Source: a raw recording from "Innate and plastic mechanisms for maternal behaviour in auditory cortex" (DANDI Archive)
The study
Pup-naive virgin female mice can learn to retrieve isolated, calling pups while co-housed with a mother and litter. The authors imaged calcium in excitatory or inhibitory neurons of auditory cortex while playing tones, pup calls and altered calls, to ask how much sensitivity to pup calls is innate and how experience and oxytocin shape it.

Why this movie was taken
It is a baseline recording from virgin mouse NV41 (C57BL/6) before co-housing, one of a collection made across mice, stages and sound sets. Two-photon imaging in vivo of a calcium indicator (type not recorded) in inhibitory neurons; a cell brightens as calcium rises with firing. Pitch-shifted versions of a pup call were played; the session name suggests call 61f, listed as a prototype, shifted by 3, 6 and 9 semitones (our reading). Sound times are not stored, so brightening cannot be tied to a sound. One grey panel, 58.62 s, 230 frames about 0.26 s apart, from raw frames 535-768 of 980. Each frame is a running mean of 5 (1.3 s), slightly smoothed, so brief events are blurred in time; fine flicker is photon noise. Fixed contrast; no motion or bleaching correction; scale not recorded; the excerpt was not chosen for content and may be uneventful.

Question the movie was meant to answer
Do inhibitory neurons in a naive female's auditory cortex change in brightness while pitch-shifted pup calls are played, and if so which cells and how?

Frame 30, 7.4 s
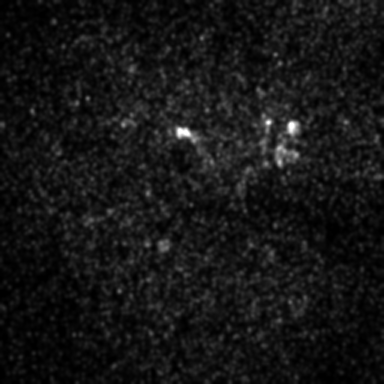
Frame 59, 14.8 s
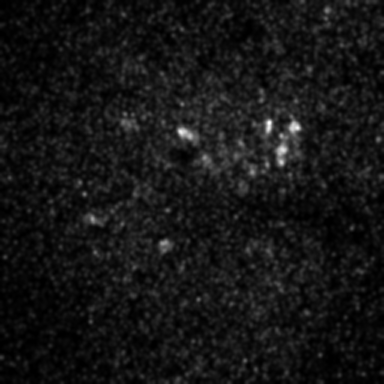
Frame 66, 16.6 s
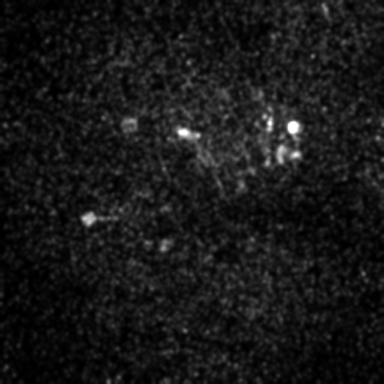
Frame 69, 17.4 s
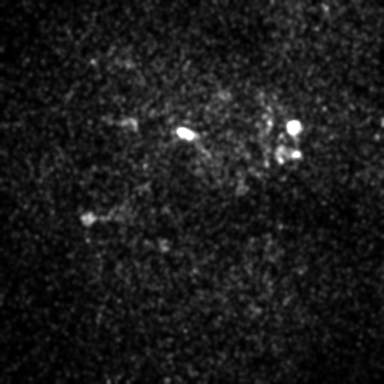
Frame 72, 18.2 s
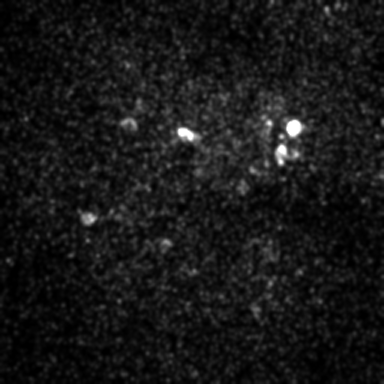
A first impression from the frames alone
Naive inhibitory network brightens together every 10.2 s. Seen: shared rises peak near 7.2, 17.4, 27.7, 37.9 and 48.1 s, and one is still growing at 58.6 s. Far more of the field gains than loses signal, and the cells do not slide sideways. Inference: a stimulus about every 40 raw frames drives pup-naive inhibitory neurons. Sound times are not stored, and a sound-evoked movement or arousal response would keep the same schedule.

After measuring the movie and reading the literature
Naive hearing cortex brightens on sound-like schedule
In a female mouse with no pup experience, the fine inhibitory fibres of hearing cortex brightened at all six steps of a 10.2-second cycle while pitch-shifted pup calls were played, and in two other mice at four of five and two of five steps of the same cycle, which points to a response to the sounds although sound times were not stored.

First, what could not be tested: sound times, silent blocks, body video, sound levels and a calcium-insensitive channel are missing, so no cause is shown.

The brain of a female mouse that has never cared for pups was filmed while pitch-shifted pup calls were played. The first reader saw the field brighten together about every 10.2 s. In the pixels this is real: the haze of fine inhibitory processes rises at six of six scheduled times, by 3.5 to 19 %, each above the off-schedule maximum of 3.4 %, the first only just. By spatial spread five of six exceed every control and the 7.2 s event does not. Sideways motion and stray light do not explain it. 'Together' needs trimming: of 16 bright spots, 3 lock to the cycle, 2 marginally and 11 not, before correcting for 16 tests.

Other animals support a stimulus, unevenly. Two more mice hearing pitch-shifted calls rise at the same raw-frame position, 5 mod 40, but at 4 of 5 and 2 of 5 scheduled times; the total is 12 of 16 against 2 of 18 with other sounds (pooled p=5e-5). Raw lengths all equal 20 plus a multiple of 40. Missing the cycle in two of the same animals under tempo calls speaks against a microscope fault, but it also means the cycle cannot be called a general sound response. A running mean of five frames widens events but cannot make a 40-frame period or a shared phase; six cycles per excerpt is few.

Size adds a tentative point. One position in every three is the largest in 3 of 3 mice; the order of the other two agrees in 2 of 3, and NV28 shows no distinct 120-frame repeat (exact p=0.017, post hoc). The session name lists 6, 3 and 9 semitone shifts, so three sounds in fixed order answered unequally is a simple reading, untested.

Why the tissue brightens remains open. Direct auditory drive is favoured at about 60 %. Sounds also evoke stereotyped movements and activity even in visual cortex, and large off-schedule rises in NV33 and NV28, one during a brain shift, show that something other than the schedule can brighten the field. Both also lose some image match at events, so slight depth movement is not excluded there.

Sound-evoked interneuron fluorescence in auditory cortex is known, and inhibitory call responses in naive virgins are in the source abstract; its text and figures could not be opened. This is a mostly expected response; the unequal sizes are worth checking against the sound log.

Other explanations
1) Sound-triggered arousal or small movement rather than auditory drive (~25-30 % as main cause): same schedule, broad haze; off-schedule haze rises at NV33 raw 715 (during a ~3 px shift) and NV28 raw 143 show that non-scheduled state or motion brightens the field. Against: no added sideways shift at scheduled events in main. No video, untested. 2) Vertical brain movement (~5 % alone): NV33 and NV28 lose match to the mean image at events (0.748 vs 0.852; 0.707 vs 0.771), though brighter haze could do that; NV41 does not. 98-99.5 % of smoothed pixels rise in NV33/NV28. 3) Microscope or light fault on a 40-frame cycle (~5 %): would give identical phase, but is missing in NV41 and NV28 under tempo calls, spares vessels, varies about five-fold and leaves some unclipped bright spots unchanged. 4) Slow spontaneous rhythm (~3 %): would not share phase across separately recorded mice, though NV28 contributes only two events. 5) Processing: a 5-frame mean widens each rise and can shift its apparent start by 2 frames, but cannot create a 40-frame period or a common raw-frame phase; the excerpt holds only six cycles and cuts the last; display clipping affects 0.025 % of pixels and hides rises in the brightest cells.

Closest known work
Nearest opened: PMC5876454 (opened in part): sound-evoked calcium fluorescence of PV, SOM and VIP interneurons in awake mouse auditory cortex, partly as whole-field signal. Same kind of event; differs in tones not pup calls. What is left as new is only the case: pitch-shifted pup calls, pup-naive females, two-photon haze, and a possible inequality between sounds. PMC9905016 (opened in part): sounds evoke stereotyped visual-cortex activity explained by small sound-specific movements; basis of the arousal rival; different area, spikes. PMC8387235 (opened in part): call-evoked auditory-cortex photometry in virgins rising with co-housing; bulk, no pitch shifts. PMC10372447 (opened in part): widespread correlated sound clusters, layer 5 corticocollicular. PMC3403242 (opened): call spike trains, putative excitatory cells, mothers vs virgins. PMC13321355, PMC13431271 (opened at search words): no pitch-shift imaging in passages seen. Source PMC7677212 and PMC6795264: not opened.

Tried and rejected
A 40-frame rhythm in every recording: rejected (pooled p=0.36; 2 of 18 scheduled times). A response at every scheduled time in every pitch mouse: rejected, 12 of 16. Four-sound cycle: size groups follow 120, not 160, frames, but NV28 is only half consistent. Earlier permutation p=0.01 used hand-entered peak amplitudes; the exact rank version gives 0.017. Tile measure in NV33 and NV28: uninformative, controls reach 1.0. All bright cells locking: rejected, 11 of 16 do not. Sound onset time: not recoverable through the 1.3 s mean.

